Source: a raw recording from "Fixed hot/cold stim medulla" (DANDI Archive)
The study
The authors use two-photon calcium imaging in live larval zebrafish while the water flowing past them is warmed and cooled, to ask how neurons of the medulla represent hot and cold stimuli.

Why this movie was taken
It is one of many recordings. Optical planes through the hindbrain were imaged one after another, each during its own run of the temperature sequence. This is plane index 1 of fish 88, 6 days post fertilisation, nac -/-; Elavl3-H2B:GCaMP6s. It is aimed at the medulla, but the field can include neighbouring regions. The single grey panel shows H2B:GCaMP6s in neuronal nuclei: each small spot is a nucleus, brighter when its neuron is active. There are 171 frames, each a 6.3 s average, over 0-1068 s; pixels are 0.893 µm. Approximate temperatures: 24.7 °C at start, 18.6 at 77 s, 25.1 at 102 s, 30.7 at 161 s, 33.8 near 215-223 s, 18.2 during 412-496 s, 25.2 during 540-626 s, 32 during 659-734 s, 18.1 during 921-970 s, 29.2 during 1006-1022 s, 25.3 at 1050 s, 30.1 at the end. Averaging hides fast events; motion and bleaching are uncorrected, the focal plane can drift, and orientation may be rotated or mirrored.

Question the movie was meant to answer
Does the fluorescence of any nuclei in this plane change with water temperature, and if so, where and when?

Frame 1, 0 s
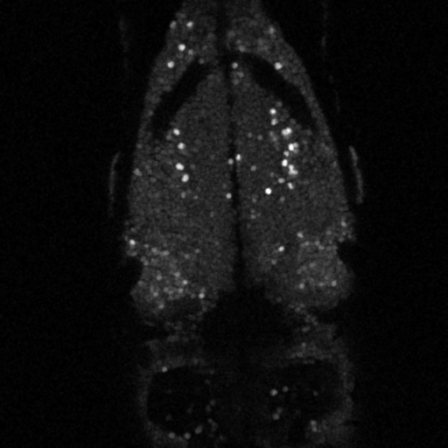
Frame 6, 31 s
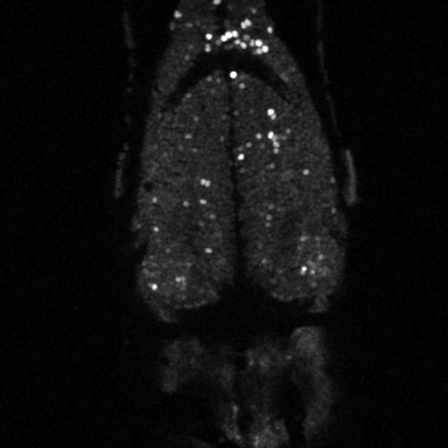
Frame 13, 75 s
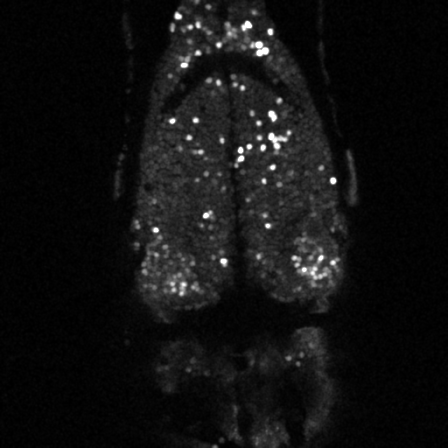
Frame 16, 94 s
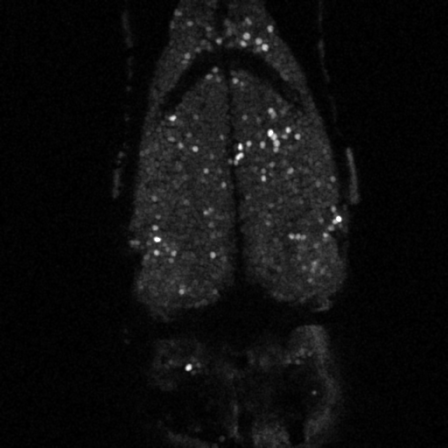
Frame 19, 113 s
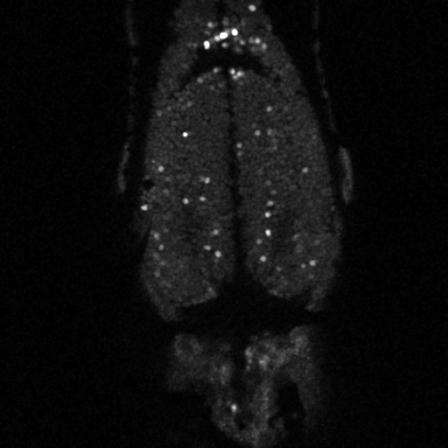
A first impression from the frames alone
Brain depth seems to follow the direction and history of temperature change, relaxing during holds, rather than temperature itself. The arch is widest during or just after cooling (377-427, 735-823, 911-942 s). It is narrowest after rewarming from cold (113-119, 540-578, 1005-1037 s), not at the hottest point (214-239 s, intermediate). It relaxes within holds: 427 to 484 s and 942 to 974 s in cold, 578 to 635 s near 25 °C. Inference: a transient thermal displacement of the mount, water, objective or tissue, roughly a high-pass-filtered copy of temperature. Such drift would have the same time course as neurons that adapt or sense the rate of change, so it could mimic exactly the responses inferred here. A slow volume change of the ventricle or brain is a less likely alternative.

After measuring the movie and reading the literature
Brain slides through focus as water temperature changes
As the water is cooled or rewarmed the fish brain shifts through the microscope's focus and tends to creep back when temperature is held, so part of the nuclei that look like fading "cold responders" follow depth rather than temperature, although other cold responses are real.

Missing tests first: no beads, z-stack, anatomical channel or constant-temperature run was available, so what moves, and by how many µm, is untested.

What is seen: the brain's depth in the plane depends on recent temperature history. In the main movie, at nearly the same 24-25 °C the brain is 186 µm wide at the start, 169 µm after rewarming from cold, 182 µm a minute later and 192 µm after cooling from heat; in the cold hold the arch shrinks from 2503 to 1512 µm². Temperature explains 20% of depth, its slope 3%, a high-passed copy 59% (shift null at most 33%). Below 28 °C the same course appears in 5 of 5 other movies (r 0.84-0.97).

It is not a clean filter. High-pass beats its null in 5 of 6 movies and fails in fish 91, where heat pushes the plane the other way. Some holds show no relaxation, and plane 0 moved less than plane 1 on near-identical ramps. A thermal displacement with opposed fast and slow parts is an inference.

Does it imitate neurons? Among ROIs picked without reference to depth, depth explains more than half the variance, and at least 0.2 more than temperature, in 92 of 302 (main), 8 of 195 (plane 0), 96 of 410 (plane 3), 119 of 440 (plane 9), 115 of 509 (fish 91) and 52 of 397 (fish 62). Depth adds over 0.1 beyond temperature and its high-pass in 114 of 302 main ROIs (2.6 for time-shifted depth), but in only 16 of 195 in plane 0 and 23 of 397 in fish 62. Truly adapting neurons would also correlate with depth, so these counts show confounding, not falsity. The cleanest event is 728-735 s at constant 32 °C: 38 of 302 ROIs changed by over 40 grey levels, against a median of 7 per transition; a dorsomedial cluster doubled (102 to 199), while the lateral cluster stayed dark (74, versus 187 in cold at similar depth). These two clusters were chosen by eye. Real cold responses remain: depth-matched cold frames had more active nuclei in 65 of 65 pairs in three movies, with neutral frames reused. The fall from 128 to 72 active nuclei in the cold hold goes with falling z and cannot be assigned to adaptation.

Nearest known: PMC8996001 already reports z-drift on cooling zebrafish and warns of misattribution. New here is the history-dependent course and its repeat. The source paper was not found.

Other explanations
1. Absolute temperature sets depth: rejected in the main movie; at 24-25 °C z spans -1.7 to +0.8, R² 0.20.
2. Instantaneous rate of change: insufficient; R² 0.03 in main, though 0.36 in fish 62 below 28 °C, where high-pass gives 0.92.
3. Swelling of brain or ventricle: about 10% as main cause, and a contribution is not excluded; no test here separates tissue deformation from axial shift fully. PMC8996001 suspected swelling on cooling.
4. Activity leaking into the depth score: about 3%; outline width and arch area agree.
5. Fish movement or muscle tone: plausible for hot phases in fish 91 (smeared frames) and the 728-735 s jump; about 7% as main cause of the shared cold/rewarm course.
6. Start-up transient. All 6 movies start displaced and settle, including plane 0 (0.91 to -0.79, at once), so relaxation carried over from a preceding run is not favoured over stage or focus settling.
7. All cold responses are depth artefact: rejected in three movies. Depth-matched cold frames hold more active nuclei than 23-26.5 °C frames in 22 of 22, 23 of 23 and 20 of 20 pairs (main, plane 3, fish 91; mean 83 vs 49, 169 vs 86, 152 vs 70), but only 10, 15 and 13 different neutral frames were used, some during ramps.

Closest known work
PMC8996001 (opened at searched passages) is nearest: larval zebrafish calcium imaging under gradual cooling. It reports z-drift, blames expansion of a 15 cm aluminium stage (3.45 µm per °C) and perhaps swelling, warns of misattributed activity, and analyses short fragments. Same: temperature-driven z-drift that can mimic neural change. Left as new: the history-dependent, partly relaxing course, its repeat in 6 movies of 3 fish, and ROI counts that follow depth.
PMC7318612 (opened at searched passages): z-motion creates apparent synaptic signals in running mice, corrected with a reference stack. Same artefact logic; locomotion, not temperature.
PMC7390641 (opened at searched passages): zebrafish tectum at several temperatures, acclimatised slowly 'to avoid artefacts'; no depth drift in the passages returned.

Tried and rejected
Plain PCA mixed depth with other change. Joint Isomap of planes 0, 1, 3 did not put plane 3 on the same axis. Hold fits often hit their bounds. The directional smear index shows no loss in heat in the main movie or plane 0 and a fall in planes 3, 9 and fish 91, 62, so it is not used as evidence there. Plane 0 Isomap is noisy (residual variance 0.47). Plane 0 frames match main-movie depths of only -0.99 to +0.38 (5-95%) against -1.71 to +1.56 for the main run, so the first reader's refutation 'different displacement on repeated ramps' is met for size, not for time course. The explanation of the start-up transient by a preceding run was dropped because plane 0 shows one too.
Averaging: 6.3 s frames can smear jumps and hide fast movement but cannot make a minutes-long change of anatomy; fixed contrast and smoothing do not move outlines; clipping at 255 flattens bright cold responses; lack of motion correction leaves the drift visible.

